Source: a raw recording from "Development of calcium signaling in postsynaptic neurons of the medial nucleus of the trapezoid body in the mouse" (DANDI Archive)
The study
The MNTB is an auditory brainstem relay of glycinergic neurons, each driven by a giant glutamatergic synapse, the calyx of Held. Calcium was imaged in brainstem slices from mice aged one day to three weeks, spanning hearing onset (about day 12), during transmitter receptor agonists or electrical stimulus trains, to ask how calcium signalling through these receptors changes with age.

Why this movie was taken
It is a 100 Hz electrical stimulation trial in a slice from a male mouse at postnatal day 14; other files use other frequencies and ages. Widefield fluorescence of GCaMP (brighter when calcium rises). Left: fluorescence, fixed contrast, not corrected for bleaching. Right: dF/F against each pixel's running 40 s median after linear detrending, black -1.5%, white +4.5%; slow or sustained changes are suppressed there, and a dip may follow from the baseline. Motion is uncorrected: paired light and dark edges suggest tissue movement; bands or uniform shifts may be optical. Every second raw frame is shown, about 2 s apart, 0 to 178.4 s, so fast events are missed. Pixels binned 4x4; scale, orientation and stimulus times not recorded.

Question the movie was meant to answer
Does calcium in MNTB cells change during a recording with 100 Hz stimulation at this age, and if so in which cells, when and for how long?

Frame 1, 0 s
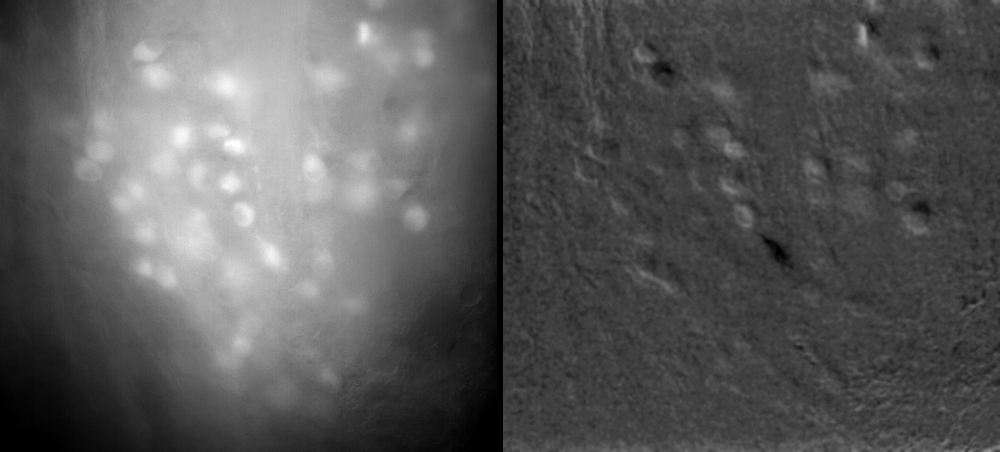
These are principal neurons of the MNTB, glycinergic cells whose round somata are each driven by one calyx of Held, a giant terminal that makes almost every presynaptic spike trigger a postsynaptic one. At postnatal day 14, just after hearing onset, a 100 Hz train should admit calcium through voltage-gated channels opened by each spike and through glutamate receptors, with internal stores possibly adding more; pumps, exchangers and buffers then remove it. The experiment asks whether that load outruns clearance, and in which cells.

Several dozen GCaMP-filled somata form a cluster over a haze of out-of-focus cells and neuropil. Some are rings with a dim centre, as expected when the sensor stays out of the nucleus; others are bright throughout, which could mean higher resting calcium, more sensor, poorer health or simply focus, so brightness alone does not show activity.

No coordinated response is evident. A few central somata sit slightly above their running baseline, and one elongated neuron sits clearly below its own, so it may brighten within the next seconds. Paired light and dark edges around several cells, and the bright streak along the cluster's lower margin, probably reflect tissue displacement, so I treat this as a resting state with slight drift.

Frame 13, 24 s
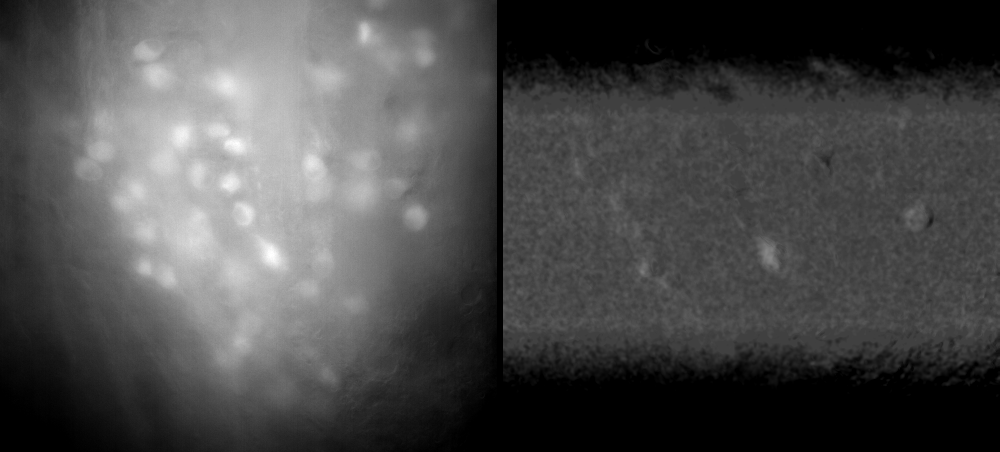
One elongated neuron raises its calcium by itself, slowly, while most of the MNTB cluster stays level. It begins below its running baseline, passes through mixed light and dark edges at 12 to 16 s, and sits above baseline across its soma at 20 and 24 s. Measured against the tissue around it, and allowing for the slice's small shifts, its fluorescence climbs from about 4 s, fastest near 16 to 20 s, and has gained between 2 and 3% by 24 s. Movement adds edges to the cell but does not make this rise.

A second neuron, a dim soma just outside the central group, does something different. It brightens as a whole cell at 12 s, peaks about 1% up at 14 s and is back by 18 s, a brief transient such as a short burst of firing would give.

A 100 Hz train reaching many calyces should lift many somata almost together, so neither event looks like a shared train response. The slow climb suggests continuing calcium entry, release from stores or failing extrusion in that one cell; these frames cannot separate them. The slightly raised central somata noted at the start faded by 8 s. The broad dark bands cut across cells and tissue alike, so they are optical, not silencing.

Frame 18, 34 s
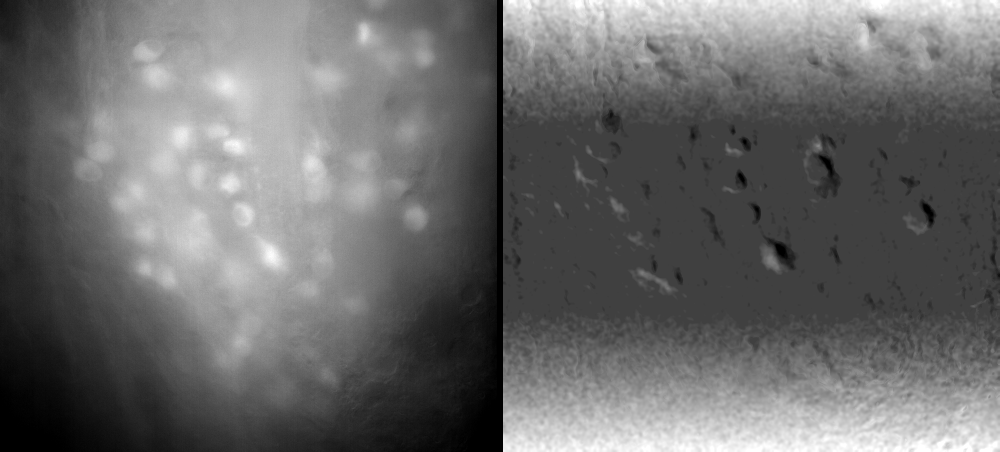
The MNTB neurons still show no coordinated calcium rise; the most visible change is the position of the tissue. From 26 s, somata across the cluster gain a light edge on one flank and a dark edge on the opposite flank, in much the same orientation from cell to cell, and the pairs strengthen through about 32 s. A calcium load should brighten each soma as a whole, and swelling should push its edges outward all round, so a shared direction fits the slice sliding by a small fraction of a cell width, perhaps from perfusion or slow settling.

The elongated neuron carries these flanks on top of a real change. With the sliding allowed for, its soma remains about 3% brighter against its surroundings than at the start, and now holds level, so its calcium has probably stayed high rather than recovered. The cell keeps the same width as it brightens, which argues against refocusing. The rounded cell at the cluster's edge shows mainly the displacement pair. Either the train has not yet arrived, or any response was too brief or small to see here. The outer bands reverse within 2 s across all tissue, too uniformly to be cellular.

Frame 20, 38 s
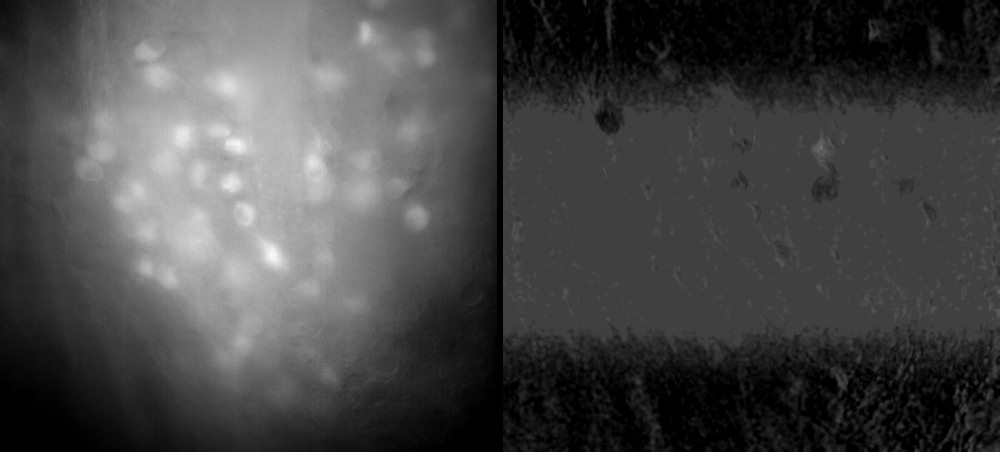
The slice passes back through its starting position and keeps sliding, and the MNTB neurons still show no shared calcium rise. The paired edges on the somata weaken at 36 s and nearly vanish by 38 s, as expected when the tissue is midway through one steady movement and so sits close to its own running baseline. The elongated neuron loses its flanks with the rest, yet its soma stays as bright against its surroundings as before, so its raised calcium has not gone with them.

A faint, out-of-focus soma on one side of the cluster stands out as evenly below its running baseline. That rounded dip covers the cell without a matching light flank. Its fluorescence has not fallen against the neighbouring tissue, so the dip is not a loss of calcium; the baseline is more likely raised by brighter moments in the same cell.

Two adjoining spots beside the midline differ, the upper light and the lower dark. Both have brightened slowly since about 20 s, by around 1%, so this bright patch may be two neurons with separate time courses. The outer bands flip from light to dark across all tissue, so they say nothing about neuronal activity.

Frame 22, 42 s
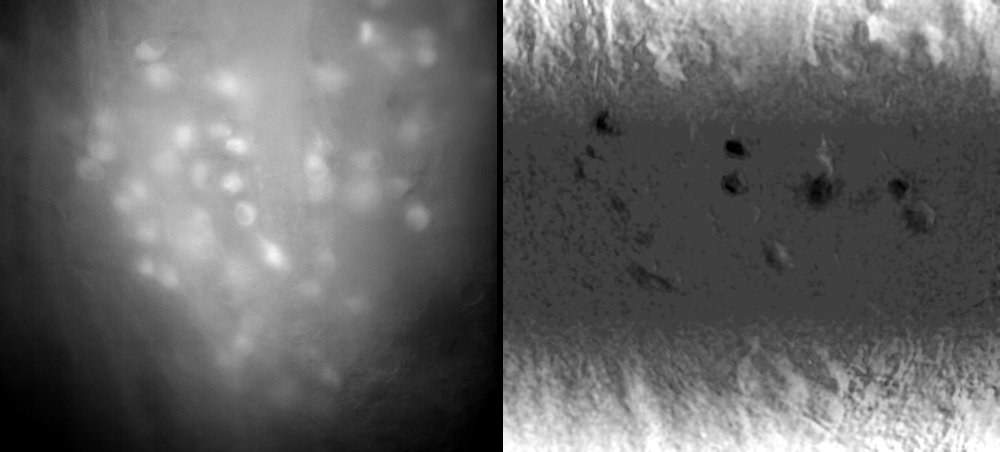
A handful of individual MNTB neurons now sit below their running baselines, but none of them is losing calcium. Two bright central somata, a bright soma beside the cluster's midline and a small neighbour farther out all darken stepwise from 38 to 42 s. The dips fill roughly soma-sized areas, mostly without a matching light flank, so sliding tissue explains them poorly.

Against their surroundings these cells hold their brightness or gain slightly: the two central somata and the lower spot beside the midline are each marginally brighter than at 34 s. The faint soma at the cluster's side that looked dark at 38 s has also begun to climb, by about half a percent. A baseline raised by later, sustained brightening in the same cells would produce just such dips, so they probably mark neurons at the start of a slow rise. The lower spot beside the midline deepens while its partner stays light, and their slow changes differ in timing, so it is probably a separate cell.

The elongated neuron and the rounded edge cell regain paired edges, which fits renewed displacement. No abrupt, shared calcium rise to a train is visible yet; the outer bands' reversal is optical.

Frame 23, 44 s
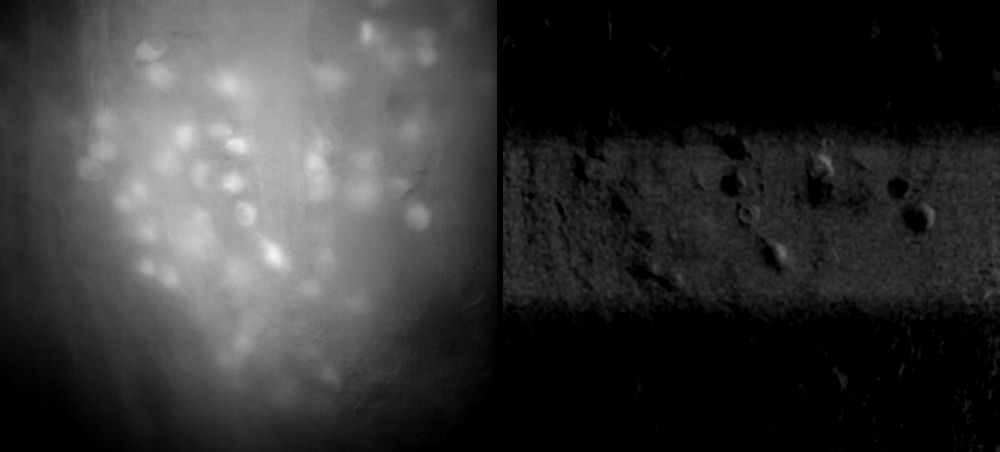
The faint soma at the side of the cluster is now clearly raising its calcium, although the dark band hides it in the running-baseline view. Against the tissue in its own rows it has brightened by about 1% since 36 s, as a whole cell. The lower of the two spots beside the midline is climbing as well, more slowly, while its upper partner has levelled off, which supports two separate neurons there.

The small round soma near the outer edge and the two bright central somata remain below their running baselines, yet their fluorescence is steady or creeping upward. Lower calcium is therefore not the explanation; a baseline raised by later brightening fits better. The small soma keeps its compact dip even as the outer bands flip across all tissue, so the dip belongs to the cell.

Displacement has meanwhile grown: the elongated neuron and the rounded edge cell sharpen their paired edges in the same orientation. A 100 Hz train driving many calyces should lift many somata at once; this frame shows slow, single-cell changes instead, though a brief response could fall between frames.

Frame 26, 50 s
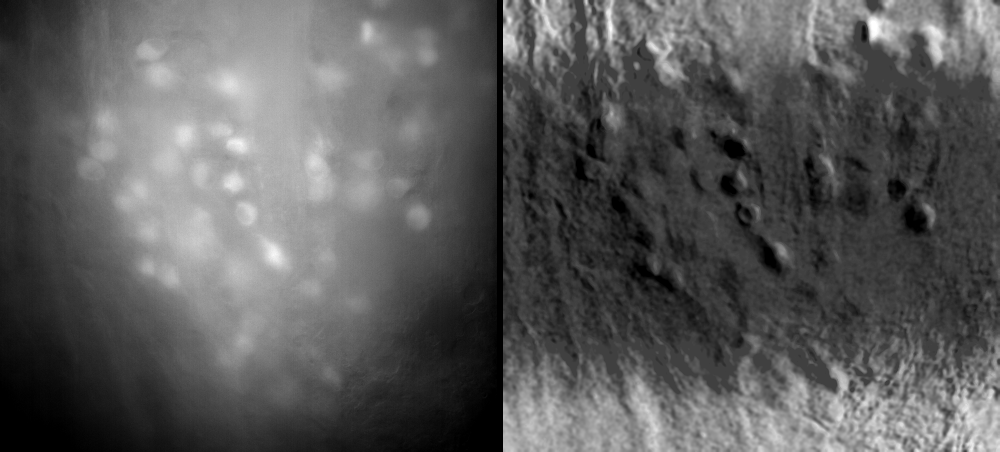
Several MNTB neurons are now brightening slowly, each on its own schedule, while the slice reaches its largest displacement so far. The faint soma at the cluster's side has gained over 2% since 36 s and is slowing. The two central somata, the small round soma and the lower spot beside the midline are each climbing too, by about half a percent since 44 s. These cells lie among neighbours that stay level, and their width does not change, so sliding or refocusing of the whole slice explains them poorly. Slow calcium loading of single cells is the likelier reading.

Most of the visible relief is still movement. The elongated neuron and the rounded edge cell keep their paired flanks, and similar light and dark relief runs through the neuropil and outer tissue, as expected if the whole slice has shifted. It also puts a light flank on the lower central soma. The dark lower spot beside the midline fades because that cell is brightening, not because the slice is returning.

No abrupt rise is shared between neurons, so nothing yet looks like a train response. The outer tissue's jump to bright at 50 s is optical, not recruitment of neurons.

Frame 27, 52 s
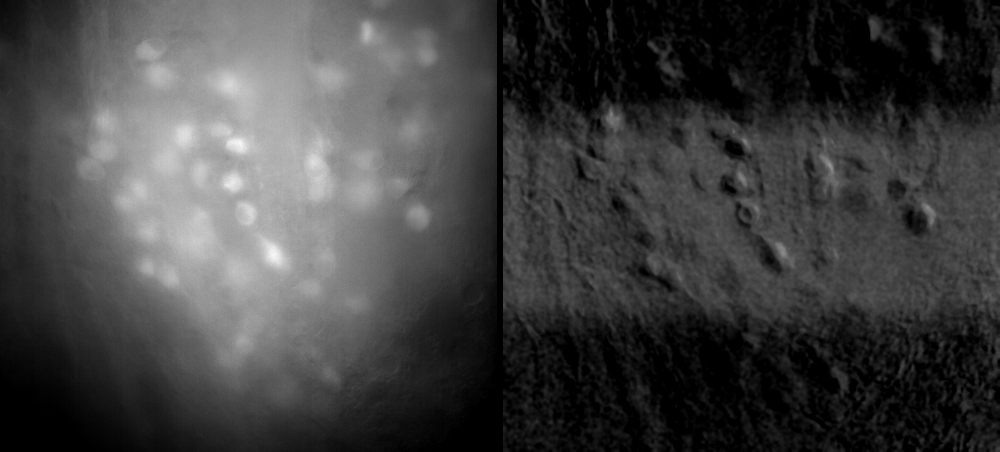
The MNTB neurons show no abrupt response from 50 to 52 s, and the slow rises simply continue. The two central somata and the small round soma gain another quarter of a percent or so against their surroundings, too little to see in one step. The faint soma at the cluster's side has nearly levelled off at its new brightness. The elongated neuron and the rounded edge cell keep the same light and dark flanks, so the slice holds close to its displaced position.

The small round soma still reads below its running baseline although its fluorescence is rising. It is therefore neither losing calcium nor recovering from a loss; it is climbing toward a level that already weighs on the baseline. The blurred, deeper soma beside the midline is also below baseline, but it shows no such climb.

Continuous gain over many seconds, without the fast onset of a spike train, suggests slow calcium entry or weakened extrusion in these particular cells. The outer tissue's flip from light to dark includes regions without visible somata, so it is optical rather than neurons falling silent.

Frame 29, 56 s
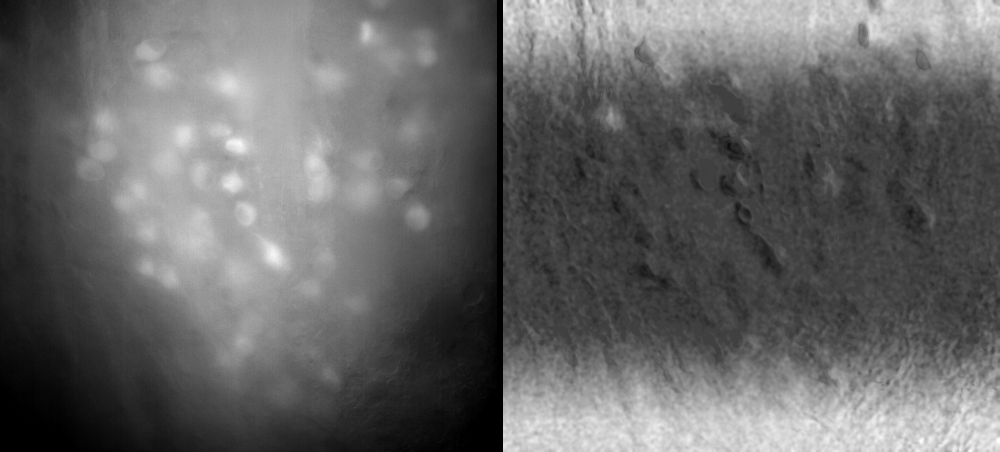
The slice relaxes part of the way toward its earlier position while several MNTB neurons go on brightening slowly. From 52 to 56 s the elongated neuron loses most of its light flank and the rounded edge cell's pair fades, while their fluorescence barely changes, as expected if displacement is easing rather than calcium falling.

The small round soma's dip fades for a different reason: the cell itself has brightened by about 1% since 44 s and is catching up with its baseline. The two central somata climb at a similar pace. The lower spot beside the midline also gains, so its lighter look is not only movement. The blurred, deeper soma next to it does not rise, and its faint dip is harder to interpret.

The soma on the cluster's side that stays slightly above baseline is the same faint cell that read dark at 38 s. It rose by more than 2% in about 15 s and has now stopped rising without falling back, so its calcium has probably stayed high. One-by-one changes of this kind are not what a train to many calyces should give. The outer tissue's flip to bright is optical.

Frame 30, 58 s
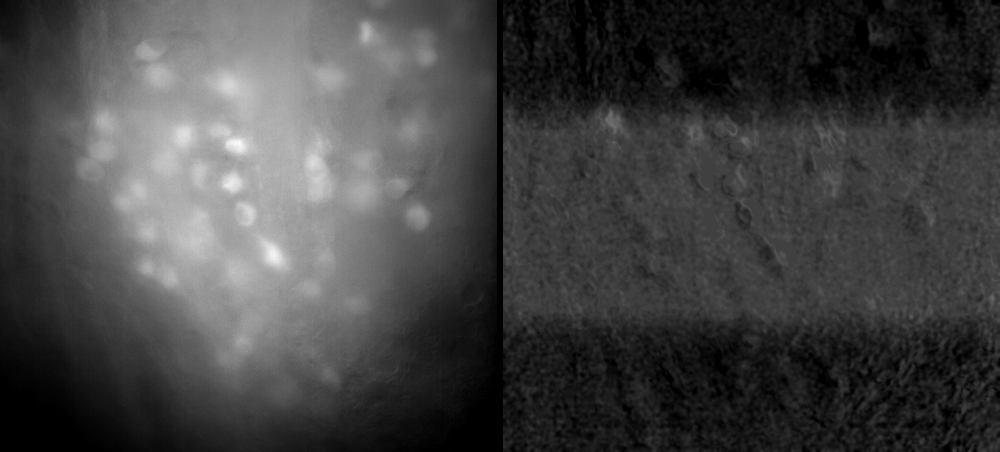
Individual MNTB neurons keep gaining brightness from 56 to 58 s, still without a shared, abrupt calcium rise, and the movement signals keep fading. The elongated neuron and its ring-shaped neighbour lose much of their dark flank and keep only a thin light edge, while their fluorescence hardly changes. That fits the slice settling back rather than calcium recovering in those cells.

The soma on the cluster's side stays above its baseline, even as the tissue just beyond it flips from bright to dark, and it holds its raised level against neighbouring tissue. Its elevation is therefore local and sustained. The two central somata and the small round soma are still climbing by about a tenth of a percent or more each second, although their running baselines hide this almost completely.

If the train were driving many calyces now, whole somata should brighten across the cluster at once. Instead, cells with flat neighbours rise at their own pace, which fits calcium building up in particular neurons better than synaptic drive.

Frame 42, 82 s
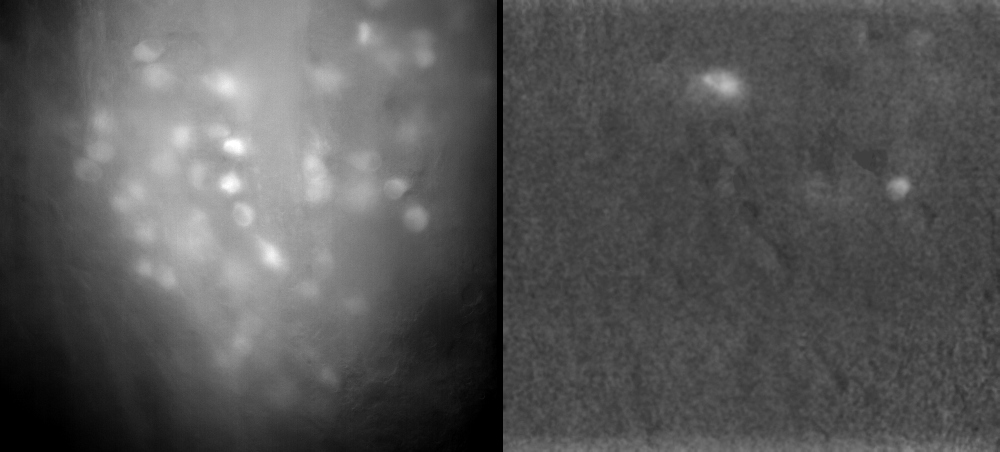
Two MNTB neurons now raise their calcium sharply and almost together, the first abrupt cellular response in this recording. The small rounded soma across the midline, beside the rounded edge cell, is already lit at 80 s, having jumped about 1.2% from 78 s; it gains a little more by 82 s. The bright soma at the top of the cluster has barely begun at 80 s, when a dark band covers it, and by 82 s has risen about 1.2%. The signal fills each cell without a dark flank, so displacement cannot explain it. The top soma's halo probably comes from scattered or out-of-focus light.

Onset within about 2 s in distant cells fits the 100 Hz train reaching two calyces whose axons survived slicing; spontaneous firing is less likely, but stimulus time is unknown. Spikes and glutamate receptors would then load calcium faster than it clears. No other soma makes a comparable step.

From 58 to 78 s the quiet was only apparent. The small rounded soma climbed slowly by about 2%, and the two bright central somata by about 2.5 to 3%, changes the running baseline conceals. The dips at 42 s therefore did mark cells that went on to brighten, and one of them, the small soma, is a responder now.

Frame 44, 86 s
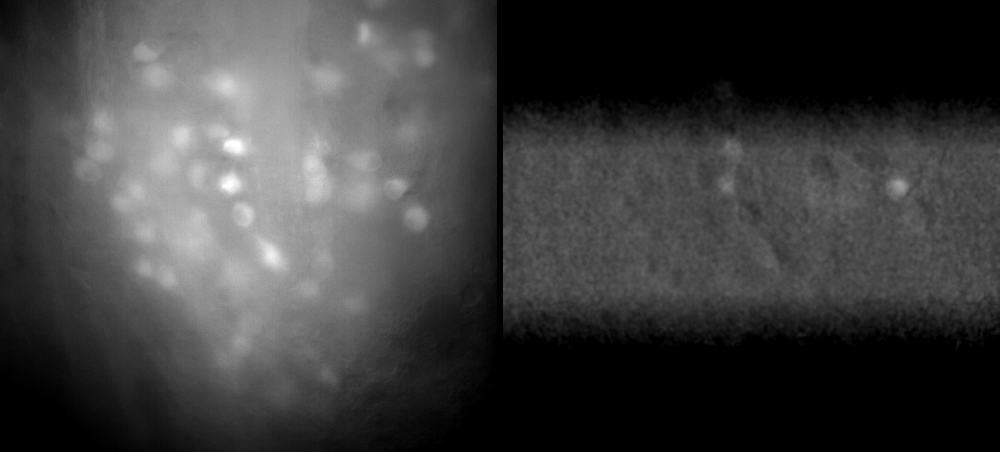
The two responding MNTB neurons now part company: one holds its calcium high, the other clears most of it. The small rounded soma across the midline stays near its peak from 80 through 86 s. The soma at the top of the cluster peaks at 84 s, about 1.6% up, and then loses roughly two thirds of that rise by 86 s. A band of lost light covers it in that frame, but the soma can still be compared with tissue in the same rows, so the fall is real.

GCaMP usually reports the end of a brief load with decay over a second or two. The top soma fits that, with calcium entry stopping soon after 84 s. The small soma's plateau suggests that calcium is still entering it, or that its extrusion is slow; it was also already brightening before the jump. The train's duration is unknown.

The two bright central somata look faintly light at 84 and 86 s. Their fluorescence shows no step at 80 to 82 s, only the same slow climb as before, so this is continued loading rather than a later response to the train.

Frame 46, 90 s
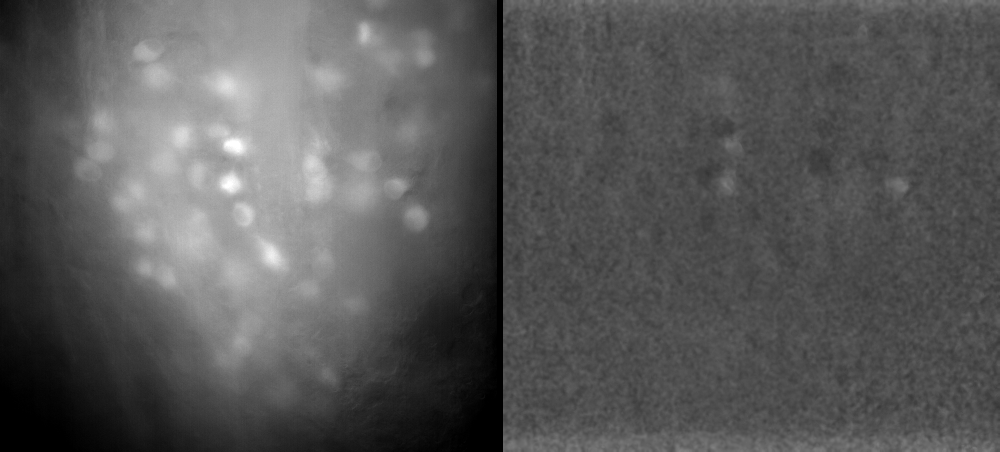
The small rounded MNTB soma starts to clear its calcium load, a few seconds after the top soma did most of its clearing. It fades stepwise from 86 to 90 s, losing over half of its jump, and stays above baseline. The soma at the top of the cluster has only a faint residue, about a quarter of its peak, and it was already near this level at 88 s, so most of its fall came within about 2 s of 84 s.

Return over several seconds in the small soma fits calcium entry having ended, with pumps, exchangers and mitochondria probably removing the load while GCaMP's own unbinding slows the readout. The two cells differ in how long entry lasted or how fast they clear, and the small soma was the one already brightening beforehand.

The two central somata keep a faint signal because their slow climb is cresting; they are still as bright against their surroundings as at any earlier time, so this is neither displacement nor recovery. The soma beside the midline is partly below baseline although its brightness is steady. No further neurons respond abruptly.

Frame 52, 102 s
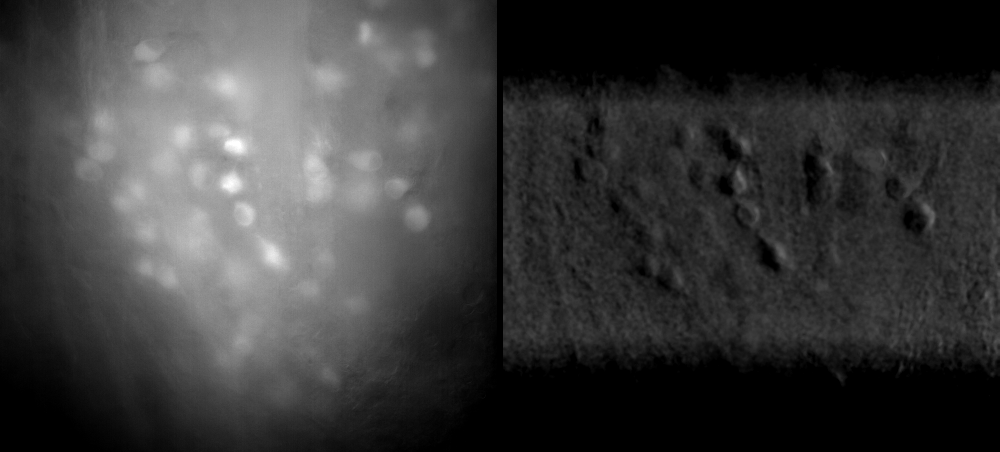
The small rounded MNTB soma finishes clearing its sharp rise, and other neurons begin slow ones. Its elevation fades in the running-baseline view by 96 to 98 s, but against neighbouring tissue it is back at its level of 78 s only by about 100 to 102 s, roughly 20 s after the jump. The top soma keeps just a trace of its rise. A slow tail like the small soma's fits extrusion and mitochondrial release after a large load, though the slow brightening it already showed before the jump makes its true endpoint uncertain.

The two central somata stop climbing and stay bright. Their fading signal is the baseline catching up, not calcium leaving. Meanwhile the ring-shaped soma beside them starts to brighten, by about 1% over these 12 s, and a dim soma next to it turns upward too. New slow risers appear where old ones level off, so the process is moving among cells rather than decaying everywhere.

At 100 to 102 s, somata across the cluster gain dark and light flanks in one shared orientation: displacement, not a second response. The black outer tissue at 102 s is optical.

